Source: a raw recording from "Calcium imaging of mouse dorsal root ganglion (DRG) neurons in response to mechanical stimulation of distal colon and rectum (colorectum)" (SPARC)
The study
The authors remove mouse colorectum with its spinal nerves and T12 to S1 DRGs, keep them alive in warm Krebs solution, stimulate the colorectum mechanically (distension, mucosal shear) and then chemically, and record which DRG neurons respond and where they lie.

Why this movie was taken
It is one of many recordings, across ganglia and mice, made to characterise colorectal sensory neurons. It shows the S1 DRG of mouse 20200123 (female, 16.7 weeks, saline group). The stimulus, inferred from the file name, is probably graded colorectal distension (15 to 60 mmHg); onset times are not recorded. VGLUT2 sensory neurons express GCaMP6f (brighter when calcium rises); only a small share of a ganglion's neurons serve the colon. Widefield. Top: fluorescence, reduced in size. Bottom: same field, aligned, each spot's rise over baseline relative to its surroundings (black none, white 5%), lightly smoothed. It hides field-wide changes; focus shifts, movement or debris can light it up, and rings or crescents during tissue shifts are probably dust. 175 frames, 0 to 34.8 s, about 0.2 s apart, one in 12 kept, so brief events may be missed. Scale unknown.

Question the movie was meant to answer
Do any neurons in this ganglion change calcium during the recording, and if so which, when and for how long?

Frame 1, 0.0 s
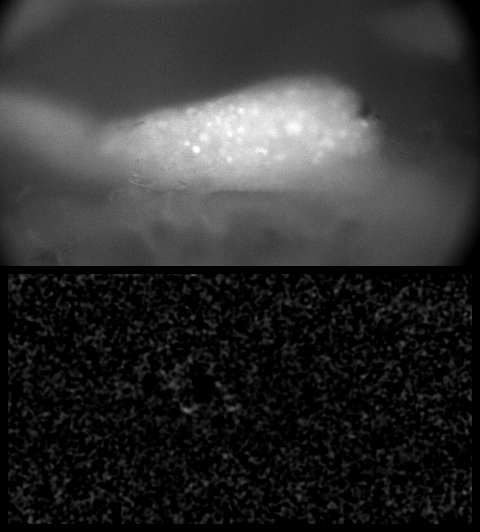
The S1 dorsal root ganglion houses the cell bodies of sensory neurons whose axons run out to peripheral targets and centrally into the spinal cord. It appears here as a swollen body packed with round somata, tapering at one end toward what is probably its nerve or root. A small share of these neurons serve the colorectum. When the wall stretches, mechanically gated channels in their endings depolarise the terminal, and spikes travel along the axon, invading the soma through its side branch. Voltage-gated calcium channels then open, and GCaMP6f brightens; in other preparations it rises within a fraction of a second and fades over a second or more as calcium is cleared. The experiment, probably graded distension, asks which somata receive such spikes.

At the start the ganglion looks quiet. Many somata are visible at rest, one especially bright, but standing brightness mixes expression, depth and resting calcium, so it does not identify a colonic afferent or a firing cell. The rise map shows no filled, soma-shaped signal, only weak crescents beside a darker patch among the somata, more likely a slight tissue shift or dust than calcium entry. Whether any neuron is about to respond cannot yet be told.

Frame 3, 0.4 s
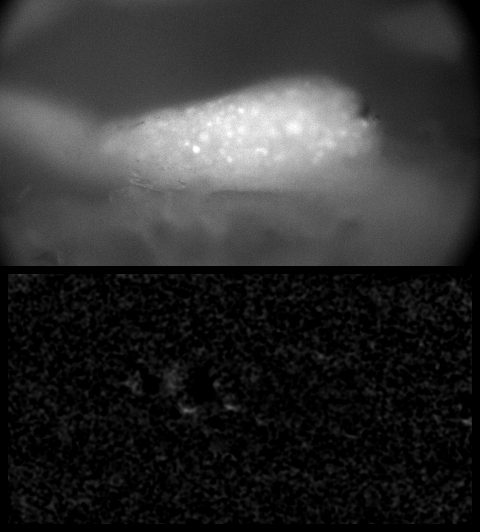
The ganglion's neurons remain quiet over these 0.4 s: no soma fills with a rise in GCaMP6f, and the somata visible at rest, including the brightest, keep their brightness. No spike train large enough to load a cell body with calcium is therefore evident, though a few isolated spikes could pass below the detection limit or between the kept frames.

The thin crescents stay in the same places beside the dark patches, and a faint haze between those patches becomes slightly clearer. A firing neuron should brighten across its whole rounded soma, whereas this haze is wider than most neighbouring somata and has no cell outline. Its pairing with dark patches and edge arcs fits a small tissue shift beneath dust better than calcium entry. A blurred deep neuron is possible, but would need a rise and decay of its own to be convincing. Without a known stimulus onset, this quiet may simply be baseline.

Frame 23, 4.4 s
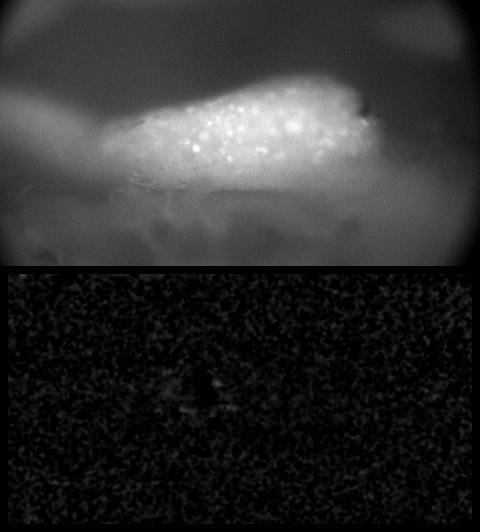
The ganglion's neurons stay almost silent over these 4 s, and then the ganglion itself is pulled. The somata visible at rest, including the brightest, hold their brightness, and no neuron shows a sustained GCaMP6f rise. Two sites do flicker: a soma on the far side of the brightest one brightens slightly near 1.0 and 3.0 s, and one within the haze near 1.4 s, each for about half a second. These small pulses exceed anything at quiet sites while the tissue is still, so a few isolated spikes, perhaps ongoing activity, are likely.

Until 4.0 s the ganglion barely moves. Between 4.0 and 4.4 s it slides by a small but clear amount, and the arcs weaken and one dark patch disappears with it, so these mark the ganglion's position over fixed dust rather than calcium. A pull along the nerve as the bowel starts to fill would explain the slide, though that is a guess. The small spot beside the remaining dark patch was already there and has no onset, so it remains only a weak candidate.

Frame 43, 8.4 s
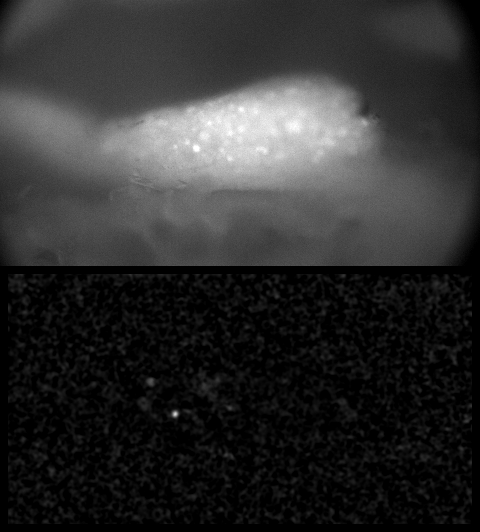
Sensory neurons in the S1 ganglion now respond, within about 0.2 s of the ganglion being pulled to a new position, where it stays to 8.4 s. Calcium rises from 4.4 to 4.6 s in at least two separate somata toward the tapered end. The clearest is a small neuron beside the brightest resting soma. Almost invisible before, it now stands out in the fluorescence itself, so dust is an unlikely explanation. It stays within about a tenth of its peak to 7.6 s, then weakens. Since GCaMP6f in DRG somata returns to baseline within 1 to 2 s of a single spike (PMC6513768), this cell must have kept spiking.

A second, broader soma peaks at 5.6 s, falls by half by 7.0 s and then levels off. As the ganglion is not moving, that fall probably reflects adaptation of its firing. Two fainter spots near them, strongest at 5.0 and 5.8 s, rise too briefly to count firmly. The shared onset with a sudden, held pull suggests a distension step, although no pressure trace confirms it. The earlier weak candidate did not rise with them, and the haze returns by 7.8 s without a cell outline, so both remain doubtful.

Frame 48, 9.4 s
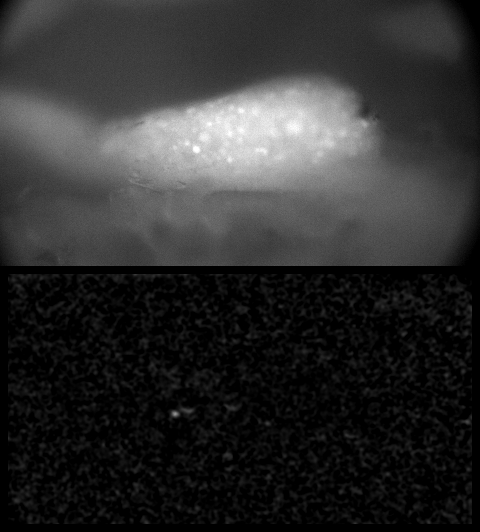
The stretch driving these neurons is probably being released. The ganglion, held displaced since 4.4 s, slides most of the way back between 8.8 and 9.4 s, so the pull lasted nearly 5 s, matching the 5 s distension steps this preparation is known for (PMC6513768). The broader soma nearer the tapered end loses its remaining GCaMP6f signal as this happens, and a fainter spot goes too. Relaxation of the wall would silence such afferents, although movement and focus may exaggerate the loss. The crescents strengthen again on the edges of bright somata because the ganglion is nearing its rest position.

The small responding neuron does not fall silent yet. Its signal began to sag at about 7.8 s, while the ganglion was still held, so its firing had probably begun to slow by adaptation before any release. From 8.4 to 9.4 s it drops only by a further tenth or two, too little for calcium clearance alone in a cell that had stopped spiking. No new neuron clearly joins in.

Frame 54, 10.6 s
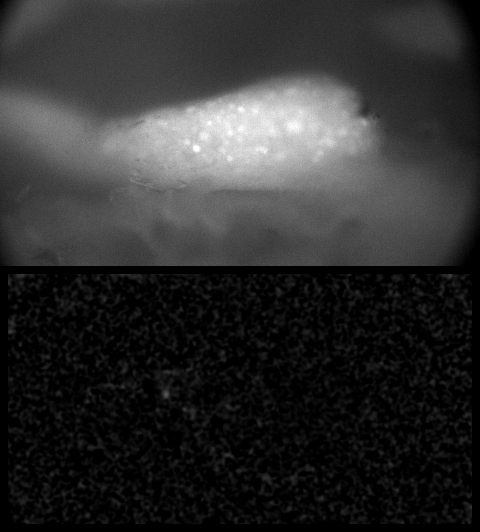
The small responding neuron finally clears its calcium, just after the ganglion has slid back towards rest. Its GCaMP6f signal falls steeply from 9.4 s, far faster than the slow sag before, and is lost in the background by 9.8 to 10.0 s. Spiking probably stopped at or soon after release of the stretch, leaving pumps and organelles to restore the resting level. Its detectable response lasted about 5 s, from an onset near 4.5 s, and the cell then stays quiet. The crescents persist through the rest period because they mark the ganglion's resting position.

At 10.6 s the ganglion jumps again in the same direction as before, and the crescents weaken in that frame, probably as a second stretch begins. A weaker, compact spot appears at the same moment, farther from the brightest soma, where a brief spot was seen at 5.8 s. It could be an afferent starting to fire, but with this much movement only a signal that persists and then decays would make it convincing.

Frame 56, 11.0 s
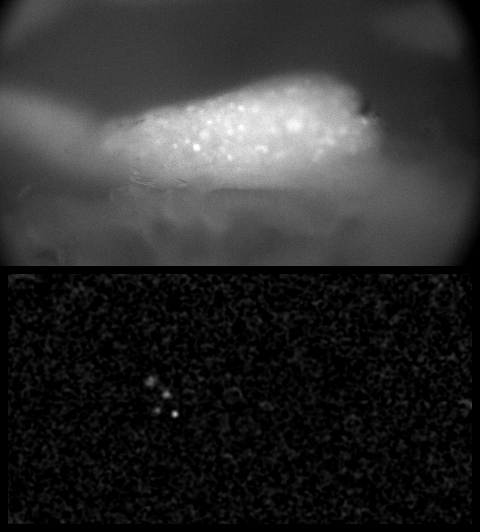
A second volley of calcium entry begins in a cluster of sensory neurons at the tapered end, 6.4 s after the first, as the ganglion is pulled again and held about a third farther than before. The doubtful spot at 10.6 s persists and strengthens after the movement ends, so it now looks like a real response, though its decay is still to be seen. By 10.8 to 11.0 s three more somata join: a smaller one, a broader soma farther toward the nerve, and the small neuron beside the brightest soma, which climbs sharply within 0.2 s. That small neuron is the earlier strong responder firing again, since it is at the same site and reappears in the fluorescence itself. The other three sites also brightened in the first volley, which makes their weak signals then more credible.

A larger pull with the same cells returning almost together suggests a stronger distension step. Tension on the ganglion itself could also excite somata, and without a pressure trace neither can be excluded.

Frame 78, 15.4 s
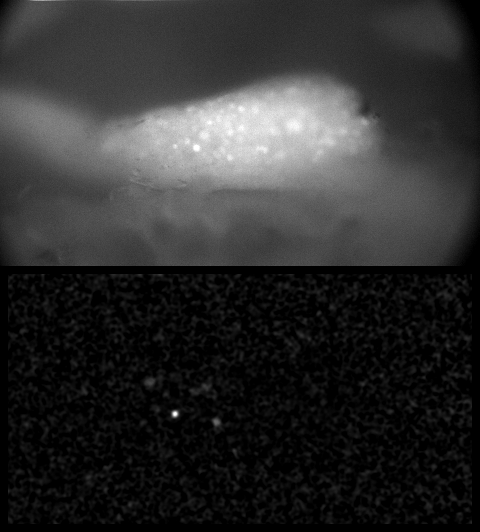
The four neurons recruited together now part ways while the ganglion is held still, so their different time courses are their own. The small neuron beside the brightest resting soma reaches the map's ceiling by 11.2 s and stays there. Its underlying fluorescence peaks near 12.0 s and eases by only about a fifth by 15.4 s, so it is still firing, slightly slower. This resembles a slowly adapting afferent under maintained stretch.

The broader soma peaks near 11.8 s and falls to less than half by 15.4 s, and the compact cell doubted at 10.6 s is gone by about 14.2 s. That decay without movement makes its response convincing. The smallest signal drops by about half, then lingers weakly. These could be faster adapting afferents, but different peripheral sites would also explain it.

A neuron on the other side of the brightest soma pulses repeatedly, near 11.4, 12.6, 13.6 and 15.4 s, strongest at 13.6 s. Each pulse jumps up within 0.2 to 0.4 s and fades in under a second, as GCaMP6f does after one or a few spikes. Since the tissue is still, movement cannot explain it.

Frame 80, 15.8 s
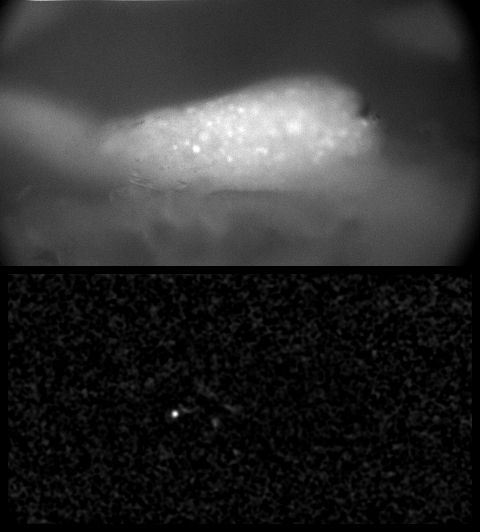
The second stretch is probably being released, yet the small neuron beside the brightest resting soma keeps its calcium high, now nearly 5 s into its second response. The ganglion, still since 11 s, begins to slide back from 15.4 s, again close to 5 s after it was pulled. Through this slide the neuron's GCaMP6f signal stays compact and near the map's ceiling. The slight dimming at 15.8 s may be focus or a small drop in firing, but not silence.

The broader soma toward the nerve behaves differently: it loses its remaining signal much faster than during its earlier slow decline. An afferent that follows wall tension would stop firing on release, although movement may add to the loss.

The pulse of the neuron on the other side of the brightest soma dies away too. It had already begun to fall before the slide and has the same shape as its earlier pulses, so this looks like ordinary calcium clearance after brief firing. Thin arcs reappear on the edges of nearby bright somata as the ganglion nears its rest position. No new neuron joins.

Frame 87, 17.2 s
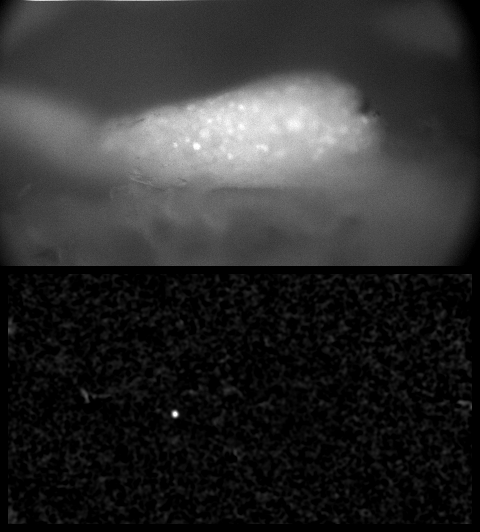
The small neuron beside the brightest resting soma goes on firing between stretches. The ganglion slides back to rest by about 16.4 s and stays there to 16.8 s, yet the cell's compact GCaMP6f signal remains at the map's ceiling and its fluorescence is undiminished. The dip at 15.8 s was therefore not the start of calcium clearance. Its response is now a little over 6 s long, longer than its first, and no longer needs a stretched wall: an afterdischarge, or ongoing activity set off by the stretch, is more likely than a slowly adapting reply to maintained tension.

The neuron on the other side of the brightest soma gives another pulse, peaking near 16.2 s and fading by 17.0 s, much like its earlier ones. Part of this pulse falls while the ganglion moves, but the matching shape makes brief firing the better explanation.

The broader soma stays silent through the rest period. At 17.0 to 17.2 s the ganglion jumps again, and the new streaks at its tapered end follow its edge, so they reflect that jump. No new neuron is convincingly recruited yet.

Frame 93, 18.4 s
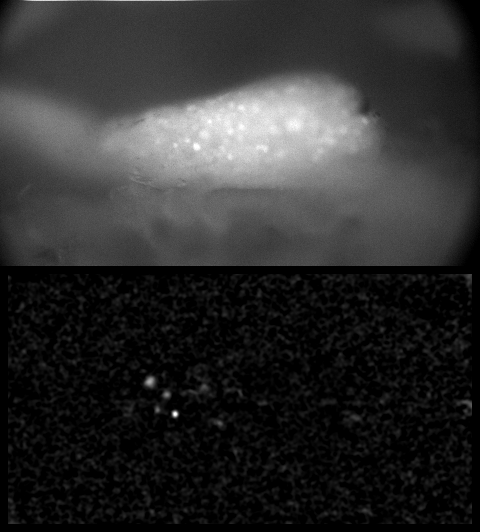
A third volley of calcium entry recruits neurons at the tapered end, 6.4 s after the second, just as the ganglion has been pulled again and held slightly farther than before. By 17.2 to 17.4 s, faint GCaMP6f signals appear in the broader soma toward the nerve and two smaller somata beside the steadily active neuron, and a compact neuron across the brightest soma pulses. The broader soma, the earlier responder, climbs until about 18.0 s, then dips slightly. The soma between the broad and small neurons reaches a plateau by 18.2 s. The edge streaks vanish while these signals grow in a ganglion that is now still, so movement is not their cause.

The neuron across the brightest soma peaks near 17.8 s and is fading by 18.4 s, one more of its short pulses. The strongly active neuron stays at the map's ceiling, and its underlying fluorescence does not step up, so the new stretch adds little to its firing. Three pulls about 6.4 s apart, each held and each farther than the last, fit a stepped distension better than colonic contractions, which would be less regular.

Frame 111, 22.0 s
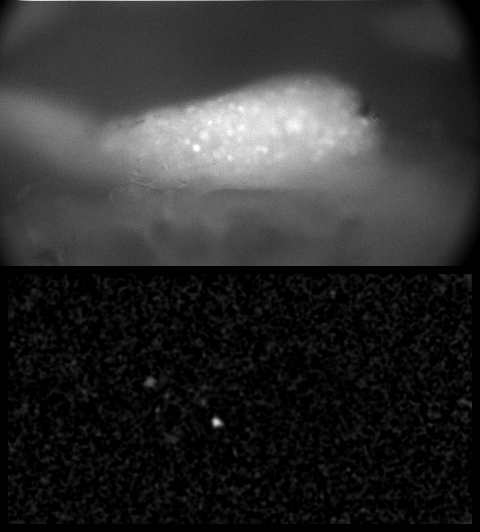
The steadily active neuron beside the brightest resting soma stops firing even though the stretch is still held, while the neuron on that soma's other side grows more active. The first cell's GCaMP6f signal weakens slightly by 19.6 s, drops sharply by 20.0 s, rebounds a little at 20.4 to 20.8 s and is gone by 21.4 s, ending a response of about 10 s. The ganglion does not move until 22.0 s, so release of stretch cannot be the cause. Adaptation or failing spike generation is more likely, with calcium pumps finishing the job once spikes stop.

The second cell pulses near 19.2 s, is faint at 20.2 s, then gives pulses that follow so closely that they add up, reaching a high level by 22.0 s. It is a convincing responder whose firing rate has probably risen. The opposite changes in these two cells argue against a shared shift, but need not be linked.

The other recruited somata recover at different rates: the one between the broad and small neurons fades to near noise by 21.6 s, the broader soma falls to about half its peak, and the smallest holds a weak, almost level signal.

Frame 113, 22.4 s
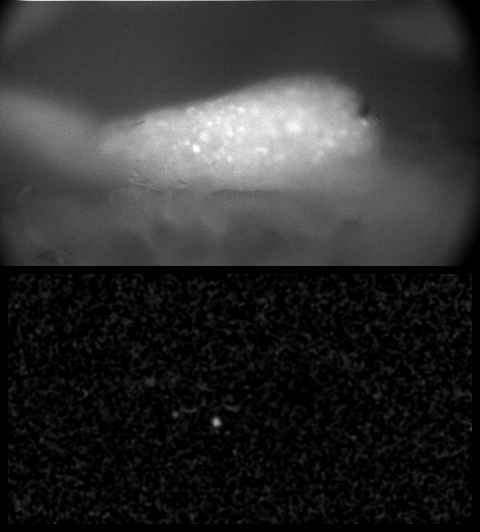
The third stretch is probably being released, and the responders react in opposite ways. The ganglion, held since 17.2 s, begins to slide back at 22.0 s. The broader soma toward the nerve loses most of its remaining GCaMP6f signal within 0.4 s, and the smallest soma loses its weak signal with it. Both had kept a signal for as long as the stretch was held, so a loss of drive on release is likely, though the moving tissue probably adds to it.

The neuron on the far side of the brightest resting soma stops climbing but keeps its calcium high. Its compact signal holds to 22.2 s and is weaker by 22.4 s. One drop during movement does not yet establish clearance.

A small, filled spot also appears at 22.4 s beside the brightest soma on the tapered side, at the site of the earlier long-lasting responder. That neuron may be starting to fire again, just as the stretch eases rather than as it is applied. However, the spot is faint, lies next to a returning arc and is seen in only one frame, so movement remains possible.

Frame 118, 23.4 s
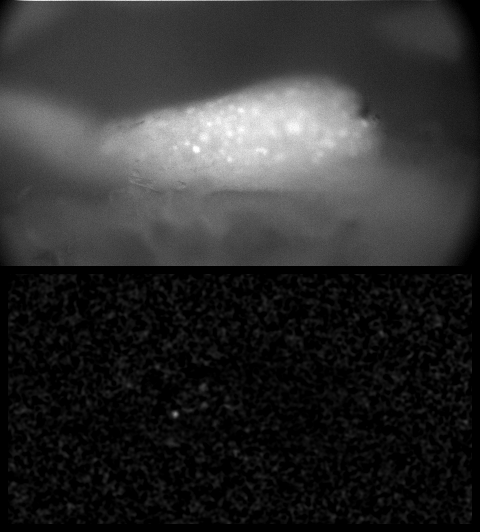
The two neurons flanking the brightest resting soma change in opposite directions while the ganglion slides back to rest. The far-side cell's GCaMP6f signal falls step by step from 22.4 s, is only faint by 23.2 s and is lost by 23.4 s. The small drop at 22.4 s was therefore the start of clearance, after spiking slowed or stopped and pumps took over.

The doubtful spot on the tapered side at 22.4 s persists, brightens a little and remains compact at 23.4 s, when a small soma also shows more clearly there in the fluorescence. It holds while the ganglion completes its slide and lies still, and the same site was dark when the ganglion rested at 10.0 to 10.4 s, so calcium entry is now more likely than a position effect. This is probably the long-lasting responder's third response, starting about 1 s after its last signal vanished. With the stretch apparently released, renewed stretch is an unlikely drive; intermittent ongoing firing fits better. The broader soma, by contrast, is silent at rest. Two faint patches at 23.4 s remain unconfirmed.

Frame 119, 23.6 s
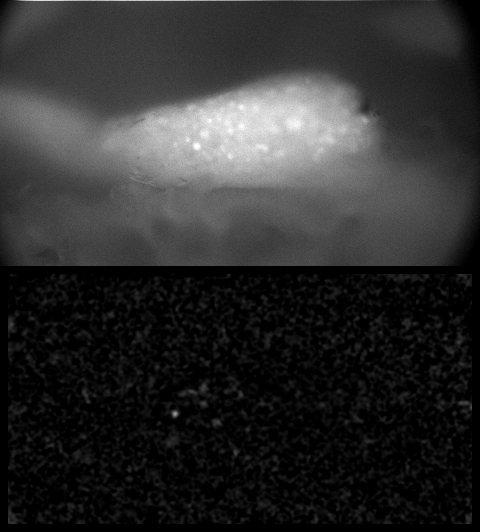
A fourth stretch probably begins here: the ganglion jumps within 0.2 s in the same direction as before, 6.6 s after the third jump and slightly farther. The small neuron on the tapered side of the brightest resting soma was already firing, and its GCaMP6f signal stays compact, at the same aligned site and about as strong as at 23.4 s, although the whole ganglion shifts and softens. A signal made by movement should have changed shape or strength here, so its third response now looks secure, with continued spiking the likeliest cause. It started before this jump, so the jump did not cause it.

The two faint patches noted at 23.4 s persist without clear growth. A streak at the tapered edge, another weak patch at the far-side neuron's site and a diffuse haze appear with the jump. In a single frame with this much movement, early calcium entry at these sites cannot be told from displacement, so no new recruitment can be claimed yet.

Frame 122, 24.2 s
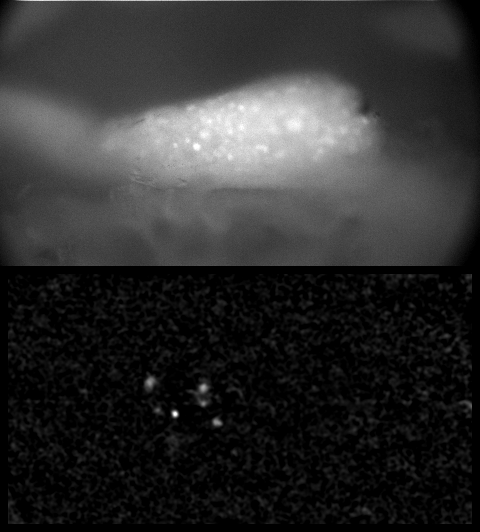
A fourth volley of calcium entry recruits a cluster of sensory neurons at the tapered end, within about 0.2 to 0.4 s of the ganglion's fourth jump, and while it is held there. The broader soma toward the nerve refills from 23.8 s, and the small soma between it and the long-lasting responder joins faintly by 24.0 s. The long-lasting responder, already active, climbs to the map's ceiling, as if the same drive added to its firing. The compact cell on the far side of the brightest resting soma, the earlier far-side responder, rises quickly by 23.8 s, peaks near 24.0 s and then eases.

Two more soma-sized signals beside the brightest soma also grow steadily. The ganglion is now still, so calcium entry is the better explanation for both, though they lie close together with arcs nearby.

Four pulls about 6.4 s apart, each followed at once by the broader soma and now by additional cells, match the published protocol of four 5 s steps from 15 to 60 mmHg (PMC6513768). On that reading this is the highest step, and the added neurons would have high thresholds.

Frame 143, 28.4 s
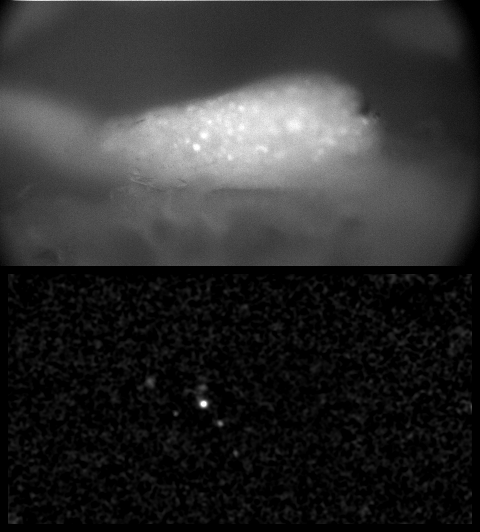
One sensory neuron now takes over as the strongest responder while the rest of the fourth volley adapts under a stretch that is still held. It is the cell of the close pair nearer the brightest resting soma. Its GCaMP6f signal climbs from 24.2 s, reaches the map's ceiling by 25.6 s and holds to 28.4 s, when the soma is also brighter in the fluorescence. A plateau near 3 s probably means continued spiking.

The long-lasting responder does the opposite, dropping from the ceiling after 24.8 s to near noise by 25.6 s. It then fires again from about 27.0 s, reaching roughly half its earlier strength at 28.0 s before falling. Since the ganglion does not move, neither the stop nor the restart follows a change in stretch. Intermittent firing, with adaptation between bouts, fits better than release.

The pair's other member and the broader soma fade slowly, as their firing adapts. The compact far-side cell nearly vanishes by 25.4 s, then gives two more short pulses, near 26.6 and 27.8 s. In still tissue these are probably brief bursts or single spikes rather than movement.

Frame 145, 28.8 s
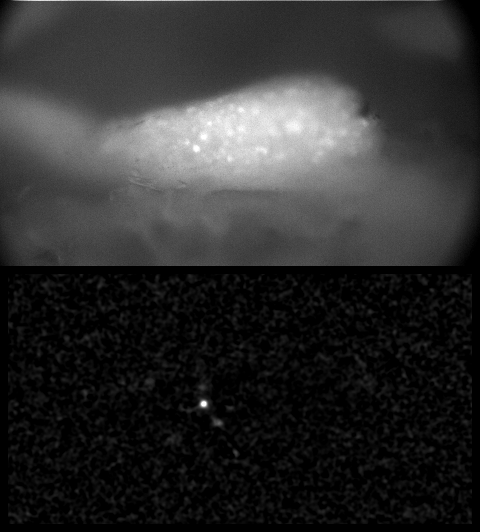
The fourth stretch is probably being released, yet the strongest responder keeps its calcium high. The ganglion, held since 23.8 s, starts to slide back after 28.4 s, again close to 5 s after it was pulled. The neuron's GCaMP6f signal stays compact and at the map's ceiling to 28.8 s, unchanged through the slide. Continued spiking, now for more than 3 s at the ceiling, remains the likeliest cause, although a moderate fall in rate would be hidden.

The broader soma toward the nerve and the other member of the close pair fade further, as expected if their drive drops with wall tension. The long-lasting responder's short bout, which peaked at 28.0 s, is nearly gone by 28.6 s. It had begun to fall just before the slide, so release need not be its cause.

The compact far-side cell blurs into a wider patch at 28.8 s, just as a thin arc appears beside the strong neuron. Movement distorts this signal, so a further pulse cannot be judged from this frame. No new neuron convincingly joins.

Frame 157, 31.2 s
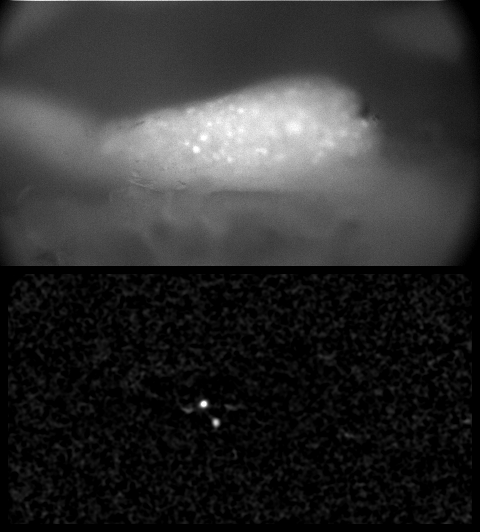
Two neurons keep firing although the stretch has probably ended. The ganglion slides back to rest by about 30.0 s and stays there, with no fifth pull. The strongest responder remains at the map's ceiling throughout, now for over 5 s, so its activity has outlasted the fourth stretch by more than 2 s. An afterdischarge is likelier than a reply to maintained tension.

The far-side neuron of the brightest resting soma pulses near 29.0 s, is lost by 29.6 s, then gives pulses from 30.0 s that follow closely enough to add up, forming a compact, filled soma by 31.2 s. The arcs on nearby somata are present both when this signal is absent and when it is strong, so movement is a poor explanation. With the ganglion at rest and no other neuron recruited, this is probably ongoing activity rather than a response. In another recording of this ganglion the same site was active before any pull, which supports that.

The strong cell's close neighbour and the broader soma toward the nerve reach background by about 30 s, completing their calcium clearance.

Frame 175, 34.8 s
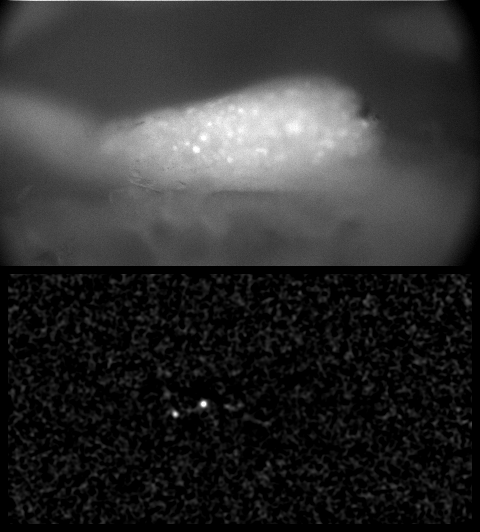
The neurons still active are no longer following a stretch: the ganglion lies at rest throughout, yet two of them fire strongly. The tapered-side neuron beside the brightest resting soma brightens slightly near 32.2 s, then fills sharply between 33.0 and 33.6 s, reappears in the fluorescence and stays strong to 34.8 s. This is the long-lasting responder again, its fifth distinct bout. The far-side cell pulses near 31.4 and 32.4 s, fades by 33.8 s and pulses once more near 34.4 s, as calcium is cleared between brief bouts of firing. The two again change in opposite directions, but with no stretch present their receptive fields cannot be loaded in turn; two irregularly active cells would cross like this by chance. A faint patch at the middle soma's site from 32.8 s may be weak firing.

The strongest responder remains at the ceiling, over 9 s in all and about 6 s beyond the last release, probably still spiking as recording ends. Detectable calcium responses thus involved only a handful of clustered neurons, most of them tied to four pulls on the ganglion, while a few also fired on their own. Whether these are colonic afferents needs the pressure trace.

